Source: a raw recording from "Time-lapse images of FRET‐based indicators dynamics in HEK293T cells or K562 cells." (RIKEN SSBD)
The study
Clustered protocadherins are cell-surface adhesion proteins involved in neuronal self-recognition. The collection tests FRET-based indicators of their binding between cells, comparing original with optimized linkers and matched with mismatched protocadherin pairs.

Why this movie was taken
It is one of several recordings of the matched γB2 pair with optimized linkers. Two separately transfected live HEK293T populations were mixed and imaged 24 h later: one expresses mouse γB2 with the donor mTurquoise2 in EC1, the other γB2 with the acceptor Venus in EC5; both lack the intracellular domain. Confocal close-up of one cell-cell contact, one plane, 60x. Two panels show the same 27.6 x 7.2 µm field: top, cyan, donor (405 nm excitation); bottom, yellow, acceptor excited directly at 515 nm, not a FRET channel. 60 frames, about 1.04 s apart, 0 to 61.1 s. Between frames 10 (9.3 s) and 11 (10.5 s), a full-power 515 nm pulse was aimed at an undrawn 2.8 µm circle, about 37% from the left and 54% from the top of each panel, to bleach Venus. In this assay, donor brightening there would indicate FRET. Lightly smoothed, 0.046 µm per pixel; fixed contrast per channel, no drift or fading correction; brightest acceptor pixels saturate.

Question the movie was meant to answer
Does donor signal at the contact change when the acceptor is bleached locally, and how do both signals behave afterwards?

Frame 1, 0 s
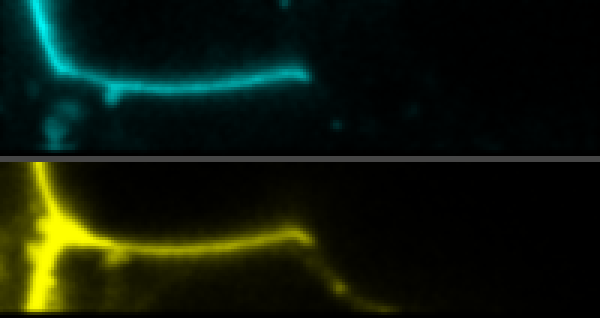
Clustered protocadherin γB2 is holding neighbouring HEK293T cells together here. In other work, matched protocadherins bind head-to-tail across the gap through EC1–EC4, and cis contacts can build these trans dimers into larger assemblies. That geometry should bring the donor mTurquoise2 in EC1 of one cell's γB2 close to the acceptor Venus in EC5 of its partner. If the two are within a few nanometres, Venus drains energy from the donor, so destroying Venus locally should make the donor brighten.

A donor cell above appears to meet acceptor cells to its left and below. Both labels follow the same thin line along the donor cell's side and underside, and both drop where that underside contact ends. Beyond that point the lower cell's free membrane carries only weak Venus, while the donor cell's continuing edge is almost unseen. γB2 is therefore enriched at the contact, as expected if trans-binding traps it, but overlap at this resolution does not prove binding.

The very bright Venus border running down from the corner is probably a contact between two acceptor cells. Faint donor patches beside it, and a small spur with both labels, may be membrane protrusions or internalised material.

The contact is unbleached, and Venus is continuous through the future target midway along it.

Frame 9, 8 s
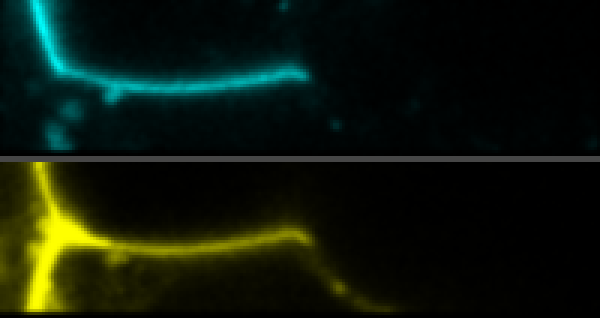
The γB2 contact holds its place through this baseline: the shared mTurquoise2 and Venus line keeps its course, and both labels still drop at the same end. Its Venus is not quite steady, though. It sinks by several percent along the whole line, as expected if routine imaging slowly bleaches it. The donor along the future target rises by only about 3%, so there is no jump before the bleach that could later be mistaken for release from FRET; the small rise could itself be early dequenching.

A fixed outline does not mean that the molecules are locked in place. γB2 could be exchanging along the membrane, or binding and unbinding, with gains matching losses. Bleaching marks one patch of Venus and can reveal such exchange.

The small structures beside the junction are more mobile. The donor patches near the bright Venus border shift and separate more clearly into two, while the outline of the spur under the contact changes slightly. Over a few seconds this fits flexing protrusions or moving vesicles, though movement through the single focal plane could look the same. The adhesive contact itself is not visibly remodelling.

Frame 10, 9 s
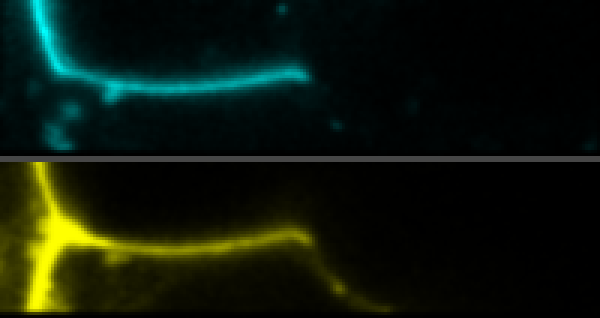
The γB2 contact is unchanged in this last view before the bleach. mTurquoise2 and Venus follow the same line, and both still drop at its free end, so adhesion is not visibly rearranging from one second to the next. This sets the reference: if FRET is occurring, the donor is already partly quenched here, and a rise confined to the patch that loses Venus would reveal it. The contact outside the target serves as an internal control for focus drift or general fading.

Only the small structures beside the junction differ. The lower donor patch now looks more hooked and the upper one more compact, while the spur stays attached to the contact. Thin donor-cell protrusions flexing through the focal plane, or vesicles, would both fit. The saturated Venus border nearby makes it hard to tell whether those patches also carry acceptor.

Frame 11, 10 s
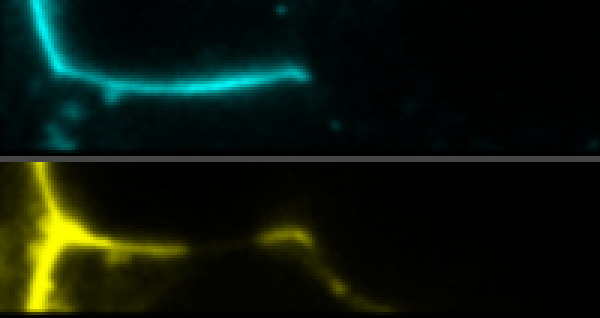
The mTurquoise2 donor has brightened by nearly half along the stretch of contact where Venus was destroyed, the response expected if γB2 pairs had been transferring energy across the cell gap. Venus there loses about nine tenths of its signal, leaving a dark stretch roughly 3.6 µm wide at half depth, somewhat wider than the aimed circle. On either side Venus drops by only about 13%, probably from stray bleaching light, and the donor gains just 2–3%. That local match argues against a focus shift or a general rise in donor signal.

Because each label sits in a different cell, the likely explanation is trans-bound γB2 holding EC1 close to its partner's EC5, within the few nanometres FRET needs. Read that way, the jump means donors here were losing about a third of their signal to Venus. Bleached Venus can no longer quench the donor, although the protein is probably still there and still bound. Venus photoconverting into a cyan-emitting product could also add signal, and this frame alone cannot exclude that. Direct light-activation of the donor is another route, but in other cyan proteins it adds only about 10–15% [PMC3072413].

The contact's course is unchanged, so the pulse did not visibly disrupt adhesion. The gap's fairly sharp edges suggest little Venus-γB2 has moved in within about a second.

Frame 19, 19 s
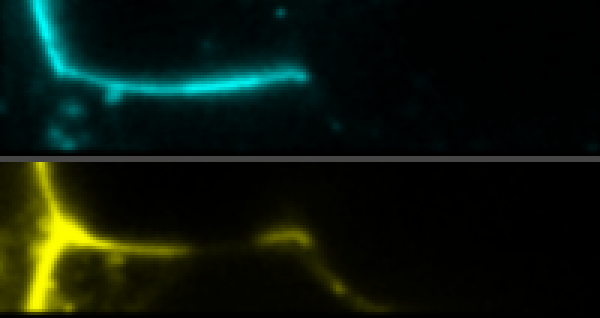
ΓB2 at the contact is barely exchanging: nine seconds after the bleach, the Venus gap is still nearly as dark and wide, with edges close to where they were. A freely diffusing membrane protein would probably have blurred a 3 µm gap noticeably by now. The slow refilling therefore suggests that most acceptor γB2 here is held in place, plausibly by trans-binding reinforced by cis contacts. Because both proteins lack the intracellular domain, anchoring through that domain cannot explain it.

The mTurquoise2 donor stays bright along the same stretch, as expected if its partners remain bound but carry dark Venus, with few fluorescent replacements arriving to quench it again. An immobile cyan photoproduct of Venus would persist too, so this does not settle that alternative.

The contact keeps its course and free end. Beside it, the spur narrows into a more compact stub and the lower donor patch separates into smaller spots, fitting continued protrusion or vesicle movement.

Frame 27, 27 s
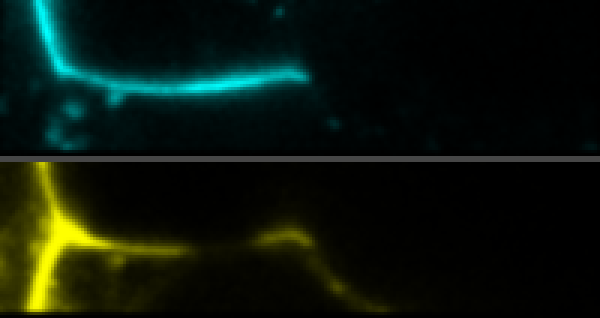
ΓB2 at the contact stays locked in place: about 17 s after the bleach, Venus is still nearly absent from the gap and its edges have barely moved. A freely diffusing membrane protein would probably have spread across much of 3 µm by now, so the case for trapping in bound assemblies is stronger. The mTurquoise2 donor stays bright over the same stretch, with no clear fall. This fits intact pairs whose dark acceptors are not being replaced, though a trapped cyan photoproduct remains possible.

Beyond the contact's end, a faint donor spot sits with a Venus spot on the lower cell's otherwise donor-poor membrane, and both weaken slightly. It could be a donor-cell protrusion or a shed fragment held by γB2. Simple bleed-through is unlikely, because the far brighter Venus border shows no matching donor line.

Near that border, the lower donor spots join again into a curved patch while the upper one stays compact, so small membrane structures keep moving beside a contact that does not.

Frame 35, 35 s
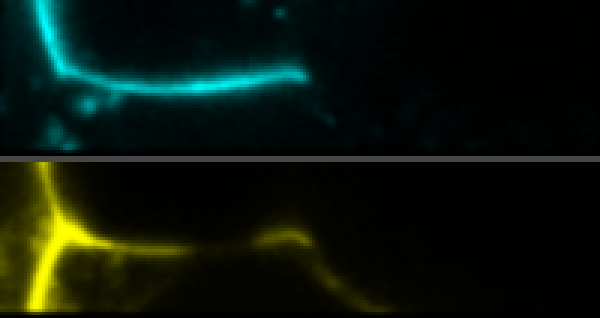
ΓB2 within the contact is still not exchanging measurably: 25 s after the bleach, Venus remains nearly absent from the gap, its edges have not clearly advanced, and the mTurquoise2 line there stays bright. Long-lived, immobile assemblies remain the best explanation for both, though a trapped cyan photoproduct would look similar.

The membrane around the contact is moving. Near the acceptor-cell border, the upper donor spot stays almost still until about 32 s, then travels roughly 0.7 µm toward the spur in about 3 s, brightening as it goes. That burst could be motor-driven vesicle transport or a flexing protrusion. The spur itself fades in both labels, so it may be retracting or leaving the focal plane.

Beyond the contact's free end, the paired donor and Venus spots slide together toward the contact from about 27 s, covering roughly 0.8 µm by 32 s, then slip about halfway back by 35 s. A faint donor strand runs between them and the contact. This joint recoil and return favours a thin donor-cell protrusion attached to the lower cell's membrane over a loose fragment.

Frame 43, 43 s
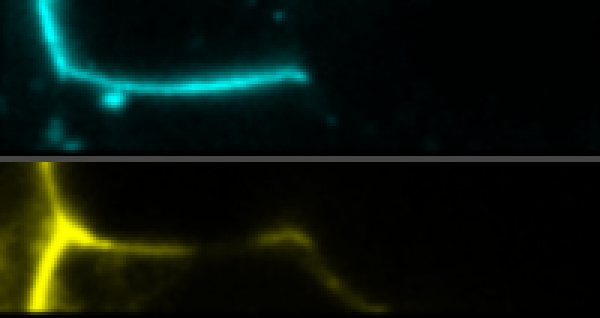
ΓB2 in the contact remains trapped: 33 s after the bleach, the Venus gap is still dark, with at most slight creep at its edges, and the mTurquoise2 line along it stays bright. Venus beside the gap has lost more than a quarter of its signal since the pulse, so fading could hide a small recovery, but substantial exchange is still not visible. As that Venus fades, the donor beside the gap has crept up by about a tenth over its pre-bleach level, as expected if routine imaging is slowly removing acceptors from bound pairs there too.

The donor membrane beside the contact is gathering itself in. The moving donor spot joins the spur through a faint bridge at about 36 s, advances most rapidly by 38 s, then rounds into a bright bud against the contact by about 40 s and stays there. This bridge and collapse favour a thin donor-cell protrusion curling back or retracting over a spur simply leaving focus, although a vesicle docking there is possible. The bud carries no clear matching Venus, so its brightness probably reflects concentrated donor membrane and is not evidence of FRET release. The lower donor spots barely move.

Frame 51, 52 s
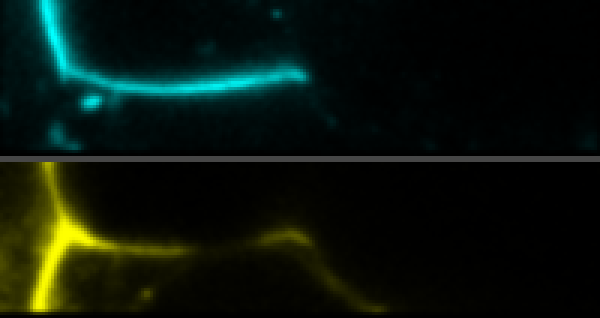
The contact keeps its γB2 in place while membrane around it moves. About 42 s after the bleach, the Venus gap persists with no clear inward movement of its edges, and mTurquoise2 there stays bright. This still fits bound, dark acceptors not being replaced, though fading could hide slight recovery and a trapped photoproduct is not excluded.

The donor bud holds against the contact until about 47 s, then moves roughly 1 µm back toward the acceptor-cell border by 51 s and pauses, leaving a faint stub at the contact. It leaves with about three times the donor signal of the spot that arrived, and the spur it left is dimmer, so it may have taken up donor membrane there, although coming fully into focus could also brighten it. Its stop-and-go travel in both directions fits a motor-driven vesicle or a mobile protrusion tip, perhaps still tethered out of focus.

A Venus spot without donor flickers at the edge of the imaged field in the lower cell from about 46 s, becomes clear inside it at 51 s and shifts about 0.7 µm toward the contact within a second. It is probably an acceptor-γB2 vesicle carried by motors into view, although it might also be moving through the focal plane.

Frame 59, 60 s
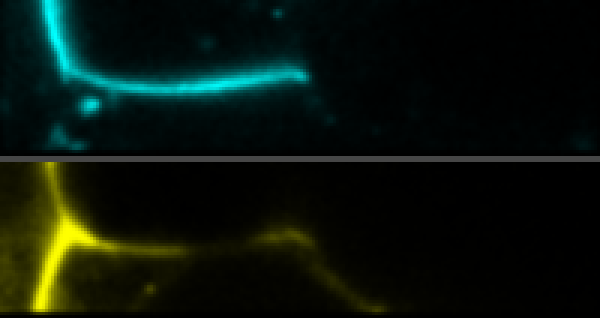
ΓB2 in the contact ends the recording almost as locked as it was just after the bleach. About 50 s on, the gap's edges have barely moved and mTurquoise2 stays bright along that stretch. Venus beside the gap has faded to little more than half its pre-bleach level; allowing for that fading, at most about a tenth of the lost Venus has returned. A typical single-pass receptor diffuses at roughly 0.2–0.4 µm²/s [PMC5579168] and would have largely refilled the gap, so most acceptor γB2 is likely held in long-lived assemblies. The lasting donor signal fits γB2 partners carrying dark Venus, but does not show that donor molecules are fixed: any donor binding those acceptors would stay unquenched. An immobile photoproduct still cannot be excluded.

Outside the gap the donor is now about 15% brighter than before the bleach, which fits slow dequenching as imaging bleaches Venus there. The donor cell's side contact has also crept about half a micrometre toward the donor cell since the start, while the contact's free end stays put.

The donor bud remains parked between the contact and the acceptor-cell border, with the faint stub still on the contact, so its travel has paused for about 9 s. Inside the lower cell, the Venus spot creeps a few tenths of a micrometre further and then only jitters, as a tethered or stalled vesicle might.

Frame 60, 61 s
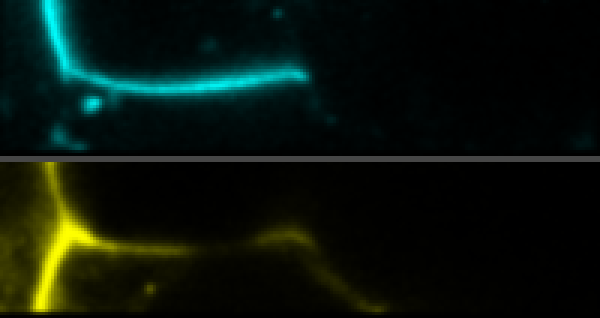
The γB2 contact does not visibly change over this last second. Venus is still missing from the bleached stretch, the gap's edges stay put, and mTurquoise2 continues unbroken across it, with differences no larger than frame-to-frame flicker. The donor bud, the faint stub on the contact and the Venus spot inside the lower cell also hold their places, so their pause continues.

The movie therefore ends with its main answer intact: the donor brightened where Venus was lost, as trans FRET between matched γB2 predicts, and neither signal clearly reversed over about 51 s. Slow acceptor exchange, probably from trapping in bound assemblies, explains both. The adhesion appears stable while small membrane structures beside it move in bursts.

One contact cannot rule out a cyan Venus photoproduct; bleaching an acceptor-only border would test for it, and a mismatched pair would test whether the donor rise requires binding.

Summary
Protocadherin γB2 probably holds these HEK293T cells together through trans pairs that bring mTurquoise2 on one cell within FRET range of Venus on its partner. Up to 9 s, both labels follow one contact and drop at its free end, fitting γB2 trapped by binding; Venus only fades slightly. At 10 s, about nine tenths of the Venus is gone from a stretch of about 3.6 µm and the donor there is nearly half brighter, as expected if it lost its energy acceptor. The dark gap then persists to 61 s with nearly fixed edges. Most acceptor γB2 therefore exchanges slowly, probably because it is held in bound assemblies, while the donor stays bright because few fluorescent acceptors replace the dark ones.

Nearby membrane is livelier. Between about 32 and 40 s, a donor spot travels to the contact and becomes a bright bud; it leaves after 47 s, about three times as bright as it arrived, and is parked by 51 s. Beyond the free end, a spot carrying both labels slides about 0.8 µm toward the contact between 27 and 32 s and partly returns. A Venus spot becomes clear in the lower cell at 51 s, moves briefly, then only jitters.

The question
Yes: donor signal rises by about 48% where Venus is bleached, shown by comparing 9 s with 10 s, against 2–3% beside it. From 10 to 61 s the donor rise is kept (about 46% at the end), and at most about a tenth of the lost Venus returns once fading is allowed for. The movie answers the descriptive question clearly, but shows trans FRET only partly, because a cyan Venus photoproduct remains possible. Two things weaken that alternative. Acceptor-only free membrane fades during imaging without a detectable gain in the donor channel, though under much gentler light. And in the sister recordings the same pulse raises donor by 30–51% with optimized linkers but only 14–21% with the original ones, despite a similar fractional loss of Venus; differing donor-to-acceptor ratios could contribute.

Outside the gap, donor climbs gradually after the pulse to about 15% above its pre-bleach level, while Venus there falls to little more than half. Gradual dequenching as imaging bleaches Venus is the likely cause, since the contact's width, and so its focus, does not change; membrane changes remain possible.

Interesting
1. Acceptor γB2 barely exchanges, refilling at least ten times more slowly than a typical single-pass receptor diffusing at 0.2–0.4 µm²/s would [PMC5579168]. Extracellular trans and cis assembly could trap it. Losing the intracellular domain may even help: the related γB4 forms ordered arrays at HEK293 contacts only without it [PMC11830823]. I am fairly confident of slow exchange, less of its cause. Compare Venus recovery on free membrane, at mismatched contacts, with full-length γB2 and with cis-interface mutants.

2. The donor bud moves both ways beside or within the acceptor cell, without clear matching Venus. It could be a curling protrusion or donor membrane taken up by its neighbour. Its movement is clear; its identity is uncertain. Fast z-stacks with a membrane dye, surface quenching and actin or microtubule inhibitors would separate these.

3. The three-cell corner and the contact along the donor cell's side creep steadily toward the donor cell, about 0.4–0.55 µm over the whole minute and about 0.3 µm of it between 27 and 52 s, while the free end stays fixed. The cells may be pulling locally on a stable adhesion. I am confident of the shift, not of force; whole-cell tilt is possible. Track bleached marks in z-stacks, with and without myosin inhibition.

